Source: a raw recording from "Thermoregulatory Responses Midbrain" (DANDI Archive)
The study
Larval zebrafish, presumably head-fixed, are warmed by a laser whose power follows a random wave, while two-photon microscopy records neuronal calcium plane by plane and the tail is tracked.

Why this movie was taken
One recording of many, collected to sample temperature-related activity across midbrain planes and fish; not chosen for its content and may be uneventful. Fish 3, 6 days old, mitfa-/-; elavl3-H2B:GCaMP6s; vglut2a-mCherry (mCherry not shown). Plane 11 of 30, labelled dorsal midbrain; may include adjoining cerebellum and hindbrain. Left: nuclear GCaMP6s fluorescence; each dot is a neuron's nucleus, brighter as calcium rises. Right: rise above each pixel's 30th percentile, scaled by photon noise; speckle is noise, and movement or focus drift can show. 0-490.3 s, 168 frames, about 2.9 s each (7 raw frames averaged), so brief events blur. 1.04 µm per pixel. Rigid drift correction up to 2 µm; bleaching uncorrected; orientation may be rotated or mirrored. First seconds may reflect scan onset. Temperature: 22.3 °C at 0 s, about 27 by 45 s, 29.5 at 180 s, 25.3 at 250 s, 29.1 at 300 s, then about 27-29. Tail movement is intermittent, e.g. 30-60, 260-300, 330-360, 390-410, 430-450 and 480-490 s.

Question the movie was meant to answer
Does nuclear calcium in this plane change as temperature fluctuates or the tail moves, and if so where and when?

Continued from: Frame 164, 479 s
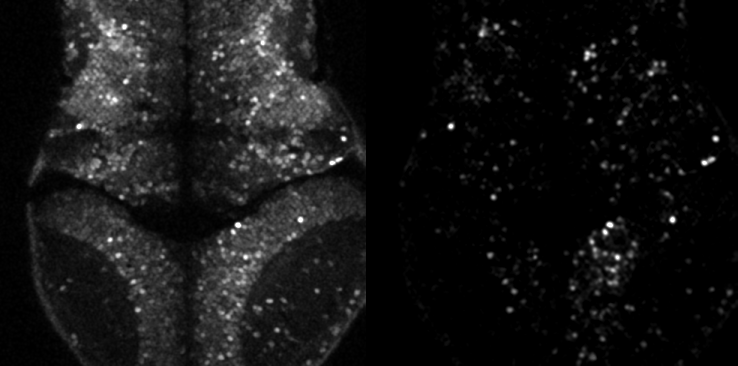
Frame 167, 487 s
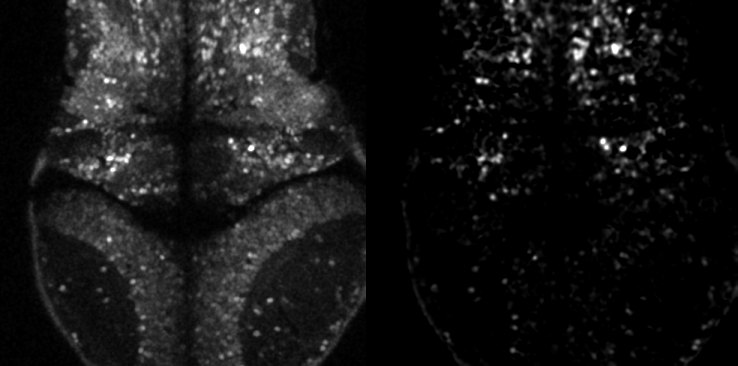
The hindbrain and cerebellum enter another movement-linked pattern as the tectal burst ends. At 481 s the burst spreads along its lobe rather than simply stopping: the bright caudal-rim cells weaken, while periventricular neurons farther from the rim, near the midline, become more active and a few neurons rise in the opposite lobe. The whole group then falls by 484 s, with resting nuclei still largely in place, so its shared drive probably stopped; the near-silence at 487 s could also include defocus.

At 487 s, within the listed tail period, hindbrain columns on both sides brighten abruptly, with three strong cerebellar cells on the burst's side and a cluster opposite. This recurrence fits motor drive or feedback. However, the hindbrain smears into a net with doubled nuclei, about 40% of its resting nuclei are lost, and lateral-edge cerebellar cells disappear, so displaced tissue probably contributes heavily. The tight medial hindbrain group had already faded by 481 s, so it is not part of this burst's decline. The tectum is not recruited, again separating its local bursts from the movement-period pattern.

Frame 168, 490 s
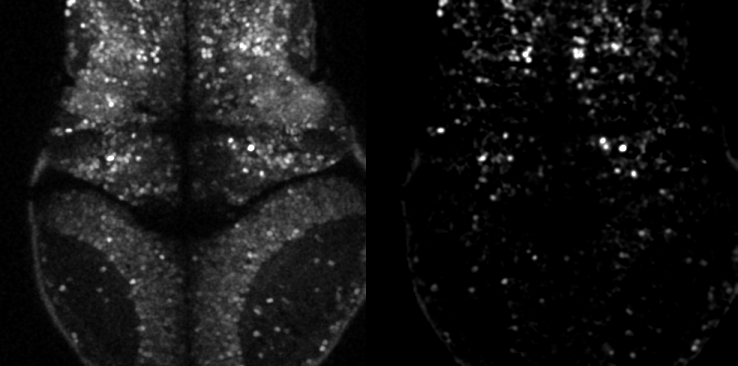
The hindbrain and cerebellum stay active on both sides within the listed tail period, while the tectum remains quiet. As the smearing clears, the hindbrain columns resolve into compact groups of nuclei flanking the midline. The three strong cerebellar cells on the earlier tectal burst's side persist, and two neighbours nearer the tectum strengthen. The opposite cluster at 487 s now looks like only a few nuclei, so I probably overcounted its active cells because of blur. A lateral neuron near the cerebellum-hindbrain border on that side also brightens.

Signal that outlasts the smear fits motor drive or feedback with slow nuclear calcium decay. However, the lateral-edge cerebellar cells have not returned, so the plane may still be shifted, and recording ends before any decay can test this.

Overall, hindbrain and medial cerebellar rises recur with tail movement but remain confounded by focus. Tectal bursts are local and separately timed, and no widespread temperature tracking is evident by eye.

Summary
Neurons in this larval zebrafish plane report firing as nuclear GCaMP6s calcium, which clears over seconds. Tectal neurons began active in both lobes (0 s) and quieted over about 6-9 s. Groups of periventricular neurons then fired in brief bursts mainly in one lobe, including 44-47, 94, 115-117, 138-144, 232-238, 250, 261, 373-376, 455 and 479-481 s. These fit tectal assemblies recruited by local excitation or visual input.

Hindbrain and medial cerebellar neurons followed a different pattern. The hindbrain brightened on both sides at about 41, 59, 129, 153, 167, 276, 291, 361, 399-408 and 487-490 s, with smaller rises at 191 and 200 s. All but 361 s, which came just after a tail period, fell in 10 s intervals with listed tail movement. Several kept their resting nuclei in place (129, 191, 200, 361 s, and mostly 41 and 153 s), so they probably reflect firing; 59, 167 and 487 s include large tissue displacement. Lateral cerebellar neurons fired in small groups on their own schedules.

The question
The movie answers this partly. Nuclear calcium clearly changes. Hindbrain signal is higher when the tail moves, but only modestly (r about 0.3 across 10 s intervals), and part of that is displacement. Motor drive or feedback is likely: a medial hindbrain stripe is locked to swimming in other larvae [PMC6134141]. Tectal bursts do not consistently match movement or temperature, and they occur near 25.3 °C (250 s) as well as in warmth.

No widespread response to warmth or cooling is evident. About a fifth of measured nuclei do vary with the rate of temperature change, but so does the texture of inactive tissue, which points to heating shifting the focus. Once that is removed only about 3% remain, a few times more than with other fish's temperature records. A small set of thermally responsive cells therefore cannot be excluded.

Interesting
First, tectal bursts reuse the same territory with different cells: one lobe's midline at 94 and 117 s, and its caudal rim at 44 and 455 s. The brightest nuclei barely overlap, so overlapping assemblies fit better than one fixed group. Confidence is fairly high for the bursts, moderate for the lack of overlap. In other larvae such assemblies persist after recent eye removal [PMC6021757]; segmenting nuclei here in darkness would test visual drive.

Second, a tight hindbrain group beside the midline brightens repeatedly at one site (206-217, 235-252, 279-285, 367-373, 390-396 and 470-479 s), often without listed movement. It may carry an internal or sensory state. Confidence is moderate; volumetric imaging with a stable red reference and cell-type markers could test this.

Third, the shared tectal activity at 0 s also appears at the start of recordings from two other fish, so a response to scan or recording onset is more likely than chance firing. Confidence is moderate. Repeated onsets at constant temperature, with and without retinal input, would test the cause.

